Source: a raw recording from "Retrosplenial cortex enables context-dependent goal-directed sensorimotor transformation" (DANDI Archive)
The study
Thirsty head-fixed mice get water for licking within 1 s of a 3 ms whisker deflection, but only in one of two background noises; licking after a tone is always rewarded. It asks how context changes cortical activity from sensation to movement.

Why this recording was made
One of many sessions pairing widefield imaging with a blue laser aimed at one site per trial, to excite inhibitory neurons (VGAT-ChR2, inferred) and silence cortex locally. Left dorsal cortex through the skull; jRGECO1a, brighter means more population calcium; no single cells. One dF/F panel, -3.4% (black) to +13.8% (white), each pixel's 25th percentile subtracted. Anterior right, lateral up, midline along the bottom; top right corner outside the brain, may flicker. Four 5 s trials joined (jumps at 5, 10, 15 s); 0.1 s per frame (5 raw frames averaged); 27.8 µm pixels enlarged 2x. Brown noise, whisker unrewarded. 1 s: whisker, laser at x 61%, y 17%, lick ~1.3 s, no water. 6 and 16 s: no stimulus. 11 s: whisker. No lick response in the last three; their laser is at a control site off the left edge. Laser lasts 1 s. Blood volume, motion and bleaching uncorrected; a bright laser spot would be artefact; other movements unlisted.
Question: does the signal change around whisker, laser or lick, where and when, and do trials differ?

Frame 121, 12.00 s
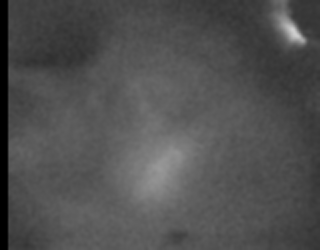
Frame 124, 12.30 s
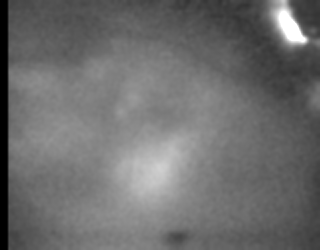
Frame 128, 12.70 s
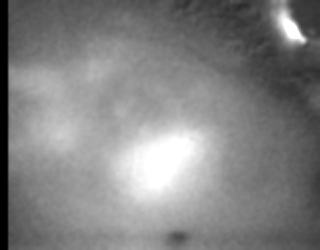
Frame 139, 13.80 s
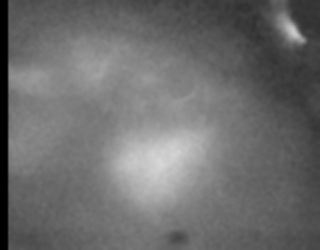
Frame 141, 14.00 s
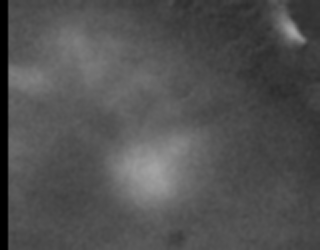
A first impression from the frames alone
A delayed surge confined to one territory pulses at the display ceiling with no listed cause. Seen: a narrow central-medial focus appears near 11.7 s, exceeds the +13.8% ceiling by 12.7 s, returns to it at about 12.8, 13.1 and 13.5 s, revives at 14.5 s and ends near 14.9 s. It is the strongest event in the movie, begins during the light and peaks 1.7-2.5 s after the whisker. Known: a direct whisker volley lasts tens to hundreds of milliseconds. Inference: a body movement, a lick after the response window or delayed arousal drove it. Margin ripple was strongest near 12.9 and 13.3 s, between the pulses, which would fit a repeated movement with a lag. The fixed borders and local excess argue against motion alone, but the ceiling hides the true peak.

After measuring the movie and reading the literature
Late limb-area surge alongside probable unlisted movement
In one trial, about a second after a whisker tap that drew no lick, the whole imaged cortex brightened for about two seconds, most over the limb area, while the picture's edge rippled as it usually does when these mice lick, so an unlisted movement is likely but unproven.

What cannot be tested comes first: there is no body video, full lick list, raw unclipped movie or blood channel, so the cause of this event is inferred. It is also one event.

Seen: after the whisker deflection at 11 s, which drew no lick response, the middle of the imaged hemisphere rose steeply from 12.0 s, reached at least 13%, and was back to 2% at 14.2 s, with a small revival at 14.5 s. Elsewhere in the movie this region never exceeds 5.4%. The rest of visible cortex rose too, to 7.1%, almost in step, so the event is cortex-wide with a local maximum, not confined. The reported pulses are roughly 1% bumps shared with surrounding cortex, no larger as focus excess than in other trials, and not significantly tied to the margin ripple (p = 0.20).

The place fits the first reader's limb territory. The authors' rule for forepaw somatosensory cortex predicts x 53%, y 64%; the measured centroid is x 51%, y 64%. Its 4 mm2 extent probably includes neighbouring areas.

Movement is the likeliest cause. Edge ripple increased 3.05-fold here. In the five indicator movies it rose 1.76-9.81-fold in 8 of 8 lick trials and 1.26-1.91-fold in the other 10 of 10 no-lick trials. The limb territory stood out in the same 8 of 8 lick trials. In three tdTomato lick trials from another mouse, comparable ripple came with focus decreases of 1.4-2.8% and rises of at most 0.4%, arguing that motion or blood did not make this 12% rise.

Several measurements limit this. Ripple accompanies licking, so it cannot separate late licking from limb movement; weak tongue-jaw and anterolateral motor signals lean towards limb movement, but the lick in trial 1 has a similar tongue-jaw ratio. The corner streak drifted before the focus, so I no longer claim that the focus came first. tdTomato shows a small focus excess of 0.5-0.7% after licks. Smaller focus excesses also occur without listed licks. The steepest rise begins at laser-off; the same laser without a whisker gave nothing comparable in two trials, but no other trial opened repeats laser plus whisker.

The joins, averaging and baseline subtraction cannot create a two-second rise in one trial; clipping does hide its peak.

In the passages I read, the source paper analyses mainly the first 120 ms and does not report this. Limb-weighted movement activity is already published (PMC11136495; PMC10097678 for imposed forelimb movement). What remains is an ordinary example, with the movement itself unmeasured.

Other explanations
1. Late licking as main driver: about 30% (inside the 80%). For: ripple and focus excess accompany licking 8 of 8. Against: tongue-jaw S1 and anterolateral motor are weak relative to the focus (8.5 and 5.0 vs >=12.5; revival 1.6 and 0.2 vs 3.3). But main trial 1, a lick trial, has a similar tongue-jaw ratio (0.64 vs 0.68), so this is weak evidence. 
2. Motion, blood or stray light making most of it: about 8%. For: real ripple and streak, streak already drifting from 2.4 to 4.2% at 11.2-11.5 s, before the focus excess; dark vessel lines at 14.5 s. Against: tdTomato result; dark midline spot rose at most 3.2% and the outside-brain patch at most 1.0%. 
3. Delayed whisker response, arousal alone or laser-offset effect: about 9%. For: steepest rise starts at laser-off (12.0 s), and laser plus whisker at the control site in this context occurs in no other trial opened. Against: same laser without whisker in trials 2 and 4 was followed by means of -0.2 and 1.2% vs 9.2% here; whisker S1 was flat at 11.0-11.3 s. 
4. Epileptiform event: about 3%. Large events are known in GCaMP6 lines (abstract opening only); no electrophysiology to test it.

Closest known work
Nearest opened: PMC11136495 (passages). Pan-cortical two-photon imaging; neurons best correlated with walking/arousal concentrated in M1 and upper/lower-limb S1 in an example session. Same: limb-weighted, widespread activity. Differs: single cells, measured movement, no whisker task. Left as new: only one example in this dataset, with movement unmeasured; no new principle. 
PMC10097678 (opened by passages): passive forelimb displacement activates forelimb S1 and M1 in widefield calcium images. Same territory; differs: imposed movement. 
PMC8285666 (not opened; abstract): widefield imaging of whisker-cued delayed licking; differs: instructed lick. 
PMC5604087 (not opened; truncated abstract): >10% dF/F epileptiform events in GCaMP6 lines; different indicator. 
PMC12779545 (not opened; abstract): brain-wide movement encoding from video.

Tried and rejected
Pulse-ripple lag as evidence of repeated movement: |r| up to 0.57 but p = 0.20. Pulses as focus-specific rhythm: shared with cortex, no larger than in other trials as excess. Claim that the focus leads the image motion: dropped, because the streak drifts by 11.3-11.5 s and the 11.6 s onset criterion also fires in a no-stimulus trial. Ripple-focus correlation within a trial: 0.71 here, but -0.00 to 0.85 in indicator lick trials, so not decisive. Laser-offset rebound: absent in trials 2 and 4, which lacked a whisker. My first focus box sat too far medial and was replaced by the half-height outline. 

Against-evidence on counts: focus excess above 1.5% also occurs without a listed lick: rec_16214078 at 11.85-12.0 s, rec_16214066 at 3.0-3.1 and 12.0-12.1 s, and 16.2-17.0 s under its own laser. 

Processing: 5-frame averaging and 0.8 px smoothing cannot make a 2 s rise; the per-pixel percentile is a constant offset; the joins are at 10 and 15 s, outside the surge. Display clipping hides the peak and can flatten or fake the top of pulses. Per-pixel F0 could affect the spatial weighting, not the contrast with other trials. Literature searches often missed known movement papers, so their silence means little.

